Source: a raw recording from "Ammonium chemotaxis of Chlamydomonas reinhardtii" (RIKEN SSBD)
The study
The authors use a Petri dish assay to test how this swimming green alga responds to ammonium, photographing wild-type strains, motility, phototaxis and ammonium-transport mutants, and AGG1 transgenic lines over about 24 h.

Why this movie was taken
It is one of three similar recordings of CC-124 (agg1-) lines expressing AGG1-3xHA. Four dishes are seen from above: line #6 in the top row, #13 in the bottom row (inferred from tag positions, uncertain). Any difference between columns is unrecorded. Each dish has agarose blocks at left and right; by the published protocol one holds 21 mM NH4Cl and the other none, but which is which is not marked. The liquid is ammonium-free, about 2 mm deep, under even white light. Green is the algae's own pigment and reflects local cell density, from movement or growth; single cells are not resolved. Frames 1, 2, 3, 5 and 9 are photos at 0.0 (setup, blocks added), 2.9, 6.6, 11.9 and 24.5 h; the others are black. About 240 µm/pixel (estimated). Dishes were cropped, centred and rescaled, so small shifts remain; exposure, tint and glare vary.

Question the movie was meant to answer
Does the distribution of these transgenic cells change relative to the two blocks over a day, and does it differ between dishes?

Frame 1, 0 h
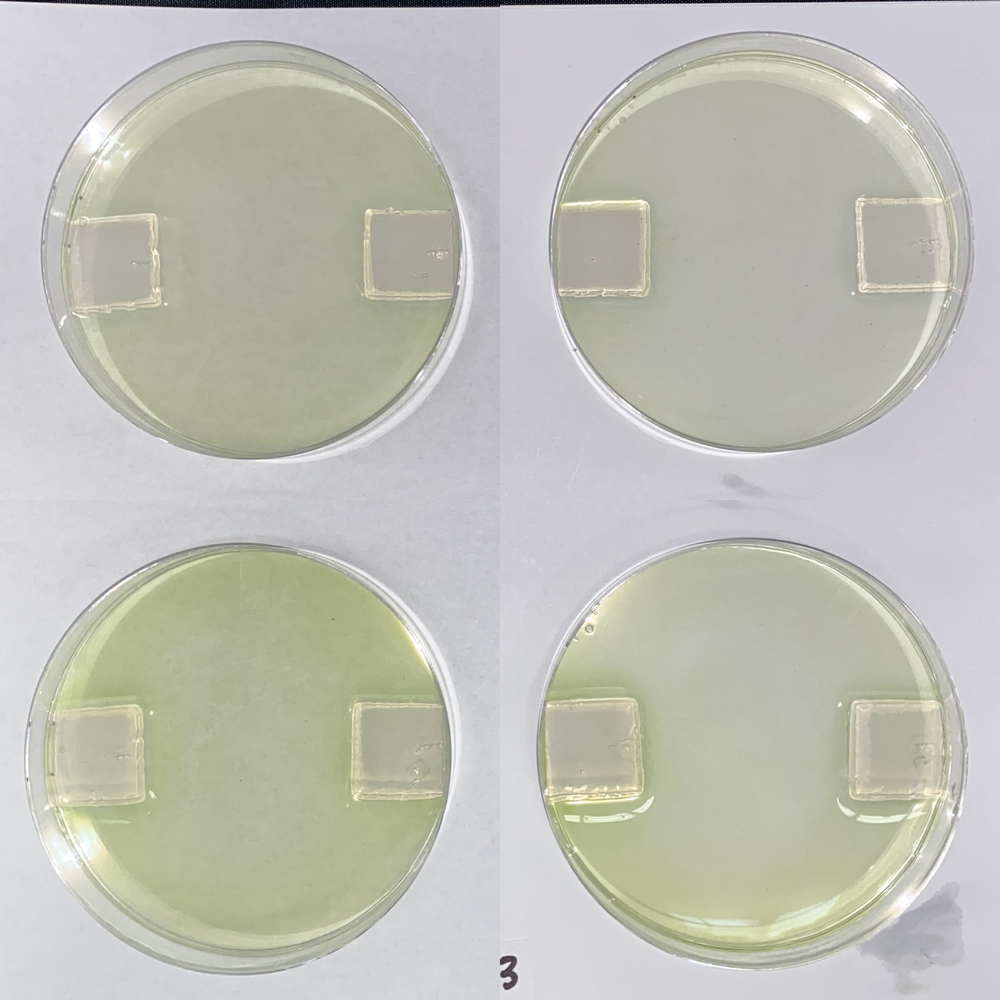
The system is a population of *Chlamydomonas*, single-celled green algae that each swim by beating two cilia. Ammonium is their preferred nitrogen source, and it matters especially to CC-124, which carries nit1 and nit2 mutations and so cannot assimilate nitrate [PMC8309459]. As ammonium leaves one block, it should spread only a few millimetres in the first hour by diffusion alone; levelling the whole dish that way would take days, so a steep gradient near the block can last unless flow mixes it. Cells that sense it can bias their swimming and accumulate. In other work, the agg1 allele of CC-124 makes phototaxis negative [PMC8309459]. Expressing tagged AGG1 here asks whether the same gene influences ammonium responses; even lighting should limit phototaxis as a competing cue.

At setup, the cells are suspended throughout all four dishes, and the agarose blocks are nearly free of pigment. No dish has a dense ring around just one block, so no ammonium-directed accumulation is evident. The populations are not perfectly uniform: the centres are paler than the margins, most clearly in the line #13 dishes, probably from pouring, handling or uneven liquid depth. Starting density differs too. Line #13 is greener than line #6, and within each line the left-column dish is about 1.4 times greener than the right, which probably means more cells at the start. Later changes must therefore be judged against each dish's own baseline.

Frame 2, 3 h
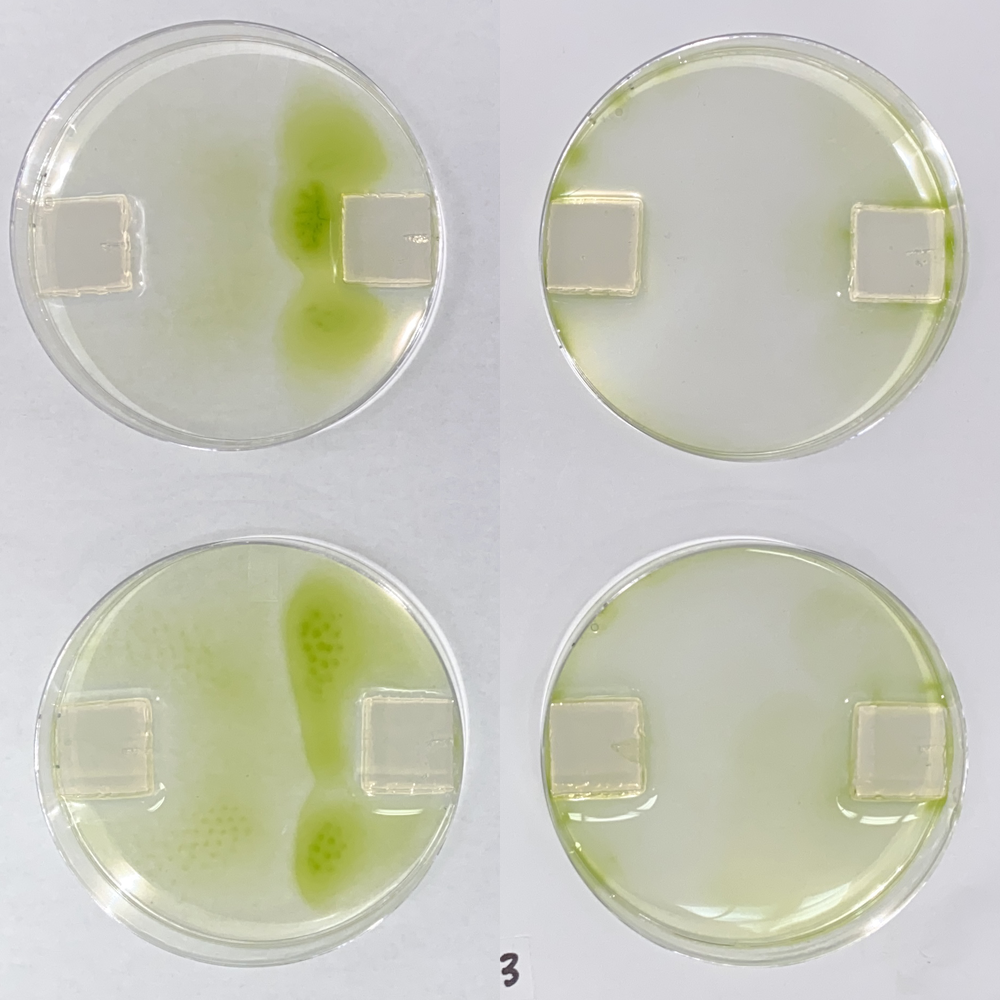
The cells have redistributed by swimming, since growth could not empty large areas within 3 h. In both left-column dishes, they have left much of the liquid and gathered in dense bands and lobes beside the right-hand block, with fainter groups toward the centre. This fits attraction to ammonium from that block, although its contents are unmarked and a shared light bias could also favour one side. The bands begin about 14-19 mm from the block face. Diffusion alone could bring dilute ammonium that far in 3 h, so the cells may be responding to its leading edge; flow may also help spread it. In flow-free lanes, wild-type cells likewise gather at an ammonium source within hours [PMC11621555].

Dark spots in line #13 and a branched patch in line #6 look like bioconvection: crowded, upward-swimming cells make the surface layer heavy, and it sinks in plumes.

In the right column, the cells respond more weakly but lean the same way. Line #6 clears its centre, gathering thinly around the right block and in spots along the opposite rim. Line #13 thins on the side of the opposite block and gains on the right block's side, while its centre keeps its density. Both lines therefore respond strongly in the left column and weakly in the right, so the unrecorded column difference, or the denser start on the left, matters more than line identity so far.

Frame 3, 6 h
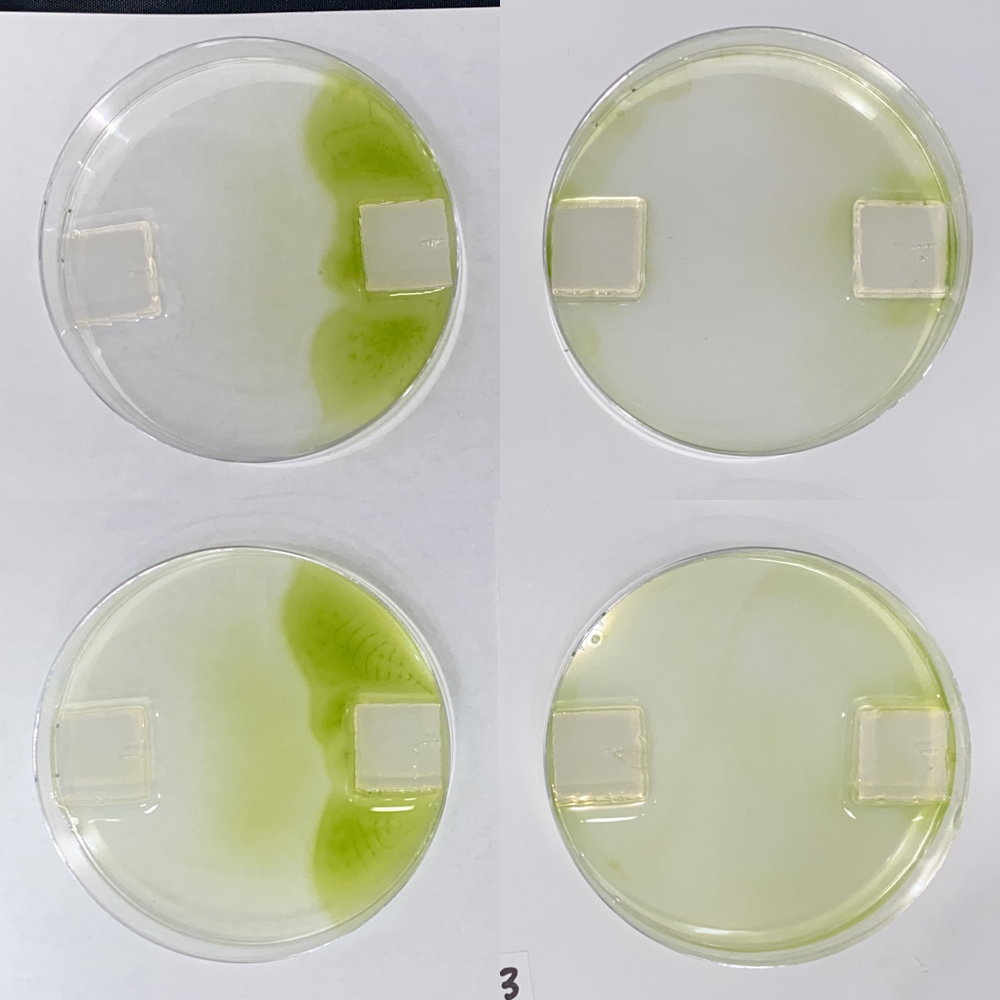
In the left-column dishes, the cells have moved closer to the right-hand block and now surround it. At 3 h they left a pale gap between their lobes and the rim; now that gap is filled. The lobes' outer boundary has drawn in too: in line #6 by only about 1-3 mm in the side lobes but by about 7 mm in front of the block, and in line #13 mostly in one side lobe. Cells may have held back at first from steep or concentrated ammonium, then advanced as the gradient relaxed, though changing flow could also have carried them in. Growth may add some pigment, but cannot explain the further clearing near the opposite block.

Fine plumes persist inside the lobes, falling into curved rows in line #13, so these crowded cells are still swimming upward and overturning. Line #13 also keeps a diffuse central population that line #6 nearly lacks, perhaps reflecting its denser start.

In the right column, line #6 gathers a little more at the right block, while its spots along the opposite rim soften into diffuse patches without a clear loss there. Line #13 evens out, refilling the area that had thinned on the opposite block's side, perhaps helped by handling, but keeps a slight excess around the right block. Both remain far weaker than the left-column responses.

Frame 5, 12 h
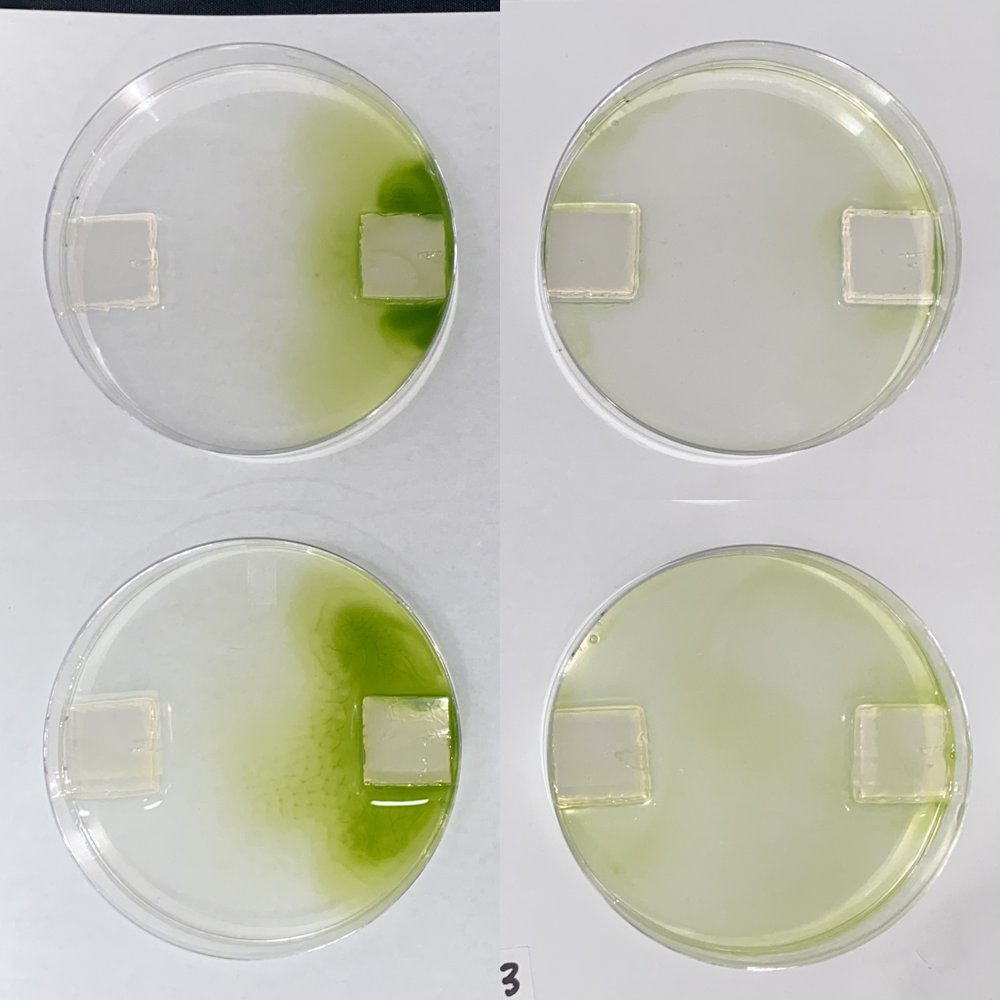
In the left-column dishes, the cells are concentrating against the right-hand block. In line #6, the broad lobes have collapsed into two dark patches where the block meets the rim, leaving a paler halo with a blurred outer edge. In line #13, the central cells have drawn toward the block, clearing more of the liquid behind them, and a dense mass now encloses it. This continued approach supports attraction to that block. Ammonium uptake by the crowd may help keep the remaining gradient steep there, although growth could now add pigment.

Line #13 forms a net-like plume pattern on the side facing the dish centre, so those cells are still swimming and overturning. Line #6's patches look smooth, perhaps because its cells have settled or slowed, or because the layer is too dense to show plumes.

The right-column dishes change much less. Line #6 remains sparse, and its faint groups around the right block fade by about a third without a matching gain elsewhere, so cells or their pigment may be starting to disappear, though a small part of the drop may be photo tint. Line #13 remains dispersed, with only a slight excess at the right block. The column difference therefore persists in both lines.

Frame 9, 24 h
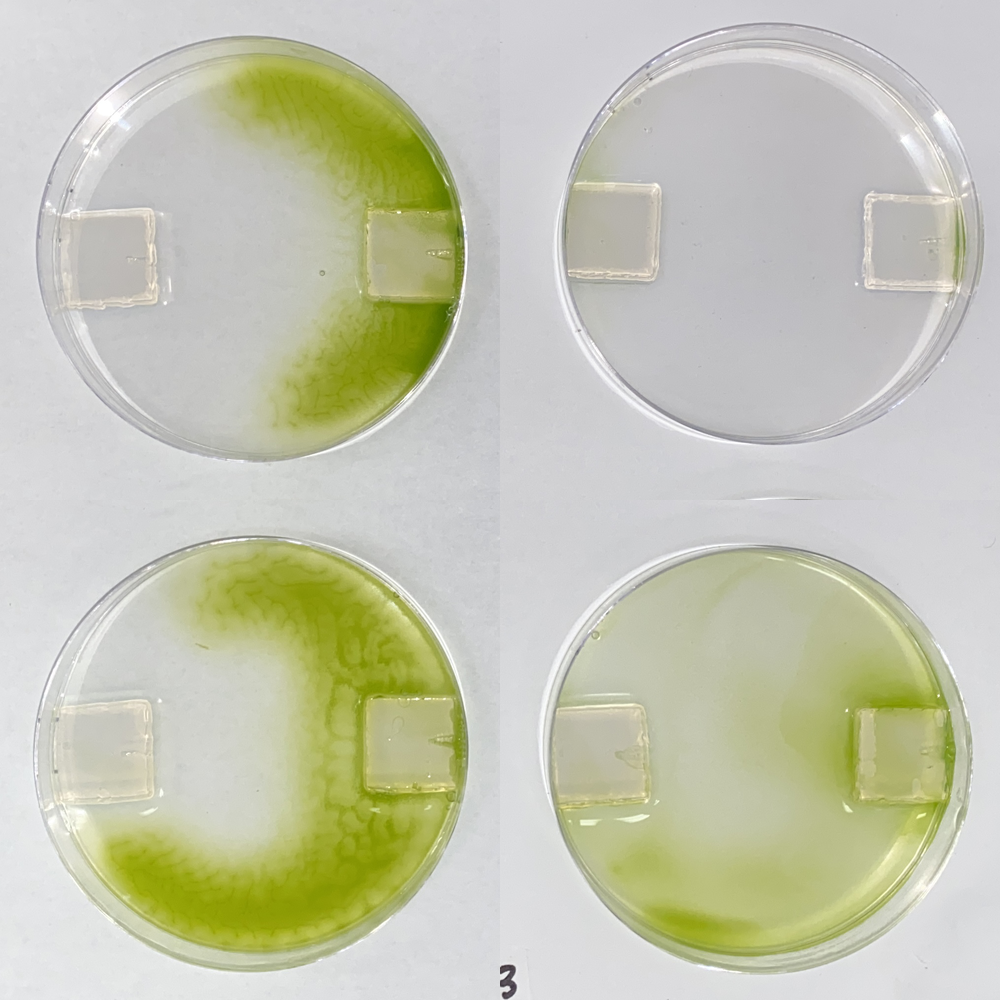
In the left-column dishes, the cells reverse their 12 h contraction and spread outward along the rim, while still avoiding most of the centre and the opposite block. Line #6's patches extend into two arms, leaving the block's inner face nearly bare, and line #13 forms a broad C whose lower arm nearly reaches the opposite block. Ammonium has probably spread and been consumed near its source, flattening the gradient that held the crowd, while convection carries cells outward. Growth has probably added to the larger pigmented area.

Branching plumes in line #6 show that many cells are still swimming, which weakens my suggestion that its patches had settled. Line #13's plume network now reaches the block.

In the right column, line #6 has lost about four-fifths of its starting pigment, leaving a thin strip behind the right block and a trace beside the left one. Settled cells would still show from above in liquid this shallow, and the blocks have not darkened, so bleaching or death and lysis are likelier than hiding. Line #13 has instead grown greener: its pigment has roughly doubled since setup, even far from the block, which points to growth or more chlorophyll per cell. Its cells now gather around the right block, perhaps a delayed, weaker attraction, but also in a patch at the lower rim toward the opposite block, which attraction to the right block would not explain. Here the two lines differ sharply, but with one dish each and differing starting densities, AGG1 cannot be credited.

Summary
*Chlamydomonas* cells swim with two cilia and can gather where a chemical cue biases their movement. Ammonium leaving a block should form a gradient that diffusion, convection and cell uptake keep reshaping; the gradient itself is not visible. At 0 h, cells filled all four dishes without gathering at one block. By 2.9 h, the left-column populations had swum into bands and lobes beside the right-hand block. They surrounded it by 6.6 h and concentrated against it by 11.9 h, clearing the opposite side. By 24.5 h, they had spread along the rim in arms, probably as the gradient flattened and flow carried them, with growth probably adding pigment. Fine plumes indicate that crowded cells kept swimming upward and sinking together.

The right-column cells responded weakly, with a slight early lean toward the same block in both lines. Line #6 then faded from about 12 h until almost no pigment remained at 24.5 h. Line #13 evened out by 6.6 h, and by 24.5 h its pigment had roughly doubled, with a gathering at the right block and another patch at the rim toward the opposite block.

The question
Partly. The distribution clearly changes: frames 2, 3 and 5 show both left-column populations gathering at the right-hand block, and frame 9 shows them still favouring that side while spreading. Growth cannot explain the early clearing, so directed swimming is likely, but the unmarked blocks prevent proof of ammonium attraction. In both sister recordings, left-column cells also gather at the right-hand block, so that preference repeats. Dishes also differ. The column contrast is strong in both lines from frame 2 onward, while the lines differ most in the right column at frame 9. Left-column dishes also started about 1.4 times denser, but density is not the whole answer: line #6 on the left and line #13 on the right began about equally green and behaved very differently. With the column variable unrecorded, one dish per combination here and no untransformed control, the movie cannot show whether AGG1-3xHA alters the response.

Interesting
1. Left-column cells stopped short of the block's rim side at 2.9 h, then filled that gap by 6.6 h. They may prefer intermediate ammonium, or flow may have held them away. Moderately sure of the pattern, unsure of the cause. Test several block concentrations while measuring ammonium and tracking flow with beads.

2. Crowds changed from spots to nets and branching plumes, and ended as arms along the rim. Bioconvection may carry both cells and ammonium, widening the response. Fairly sure of bioconvection, unsure of its transport role. Compare shallower liquid or viscous medium with dye tracing, checking that swimming remains normal.

3. Right-column line #6 lost nearly all visible pigment by 24.5 h. Settled cells would still show from above, so the cells probably bleached or died, perhaps from nitrogen starvation. The matching dish fades partly in one sister recording but greens in the other, where it started more than twice as dense, so low starting density may matter. Sure of the loss, very unsure of the cause. Resuspend and count cells, then measure viability, chlorophyll and swimming, at several starting densities with and without added ammonium.

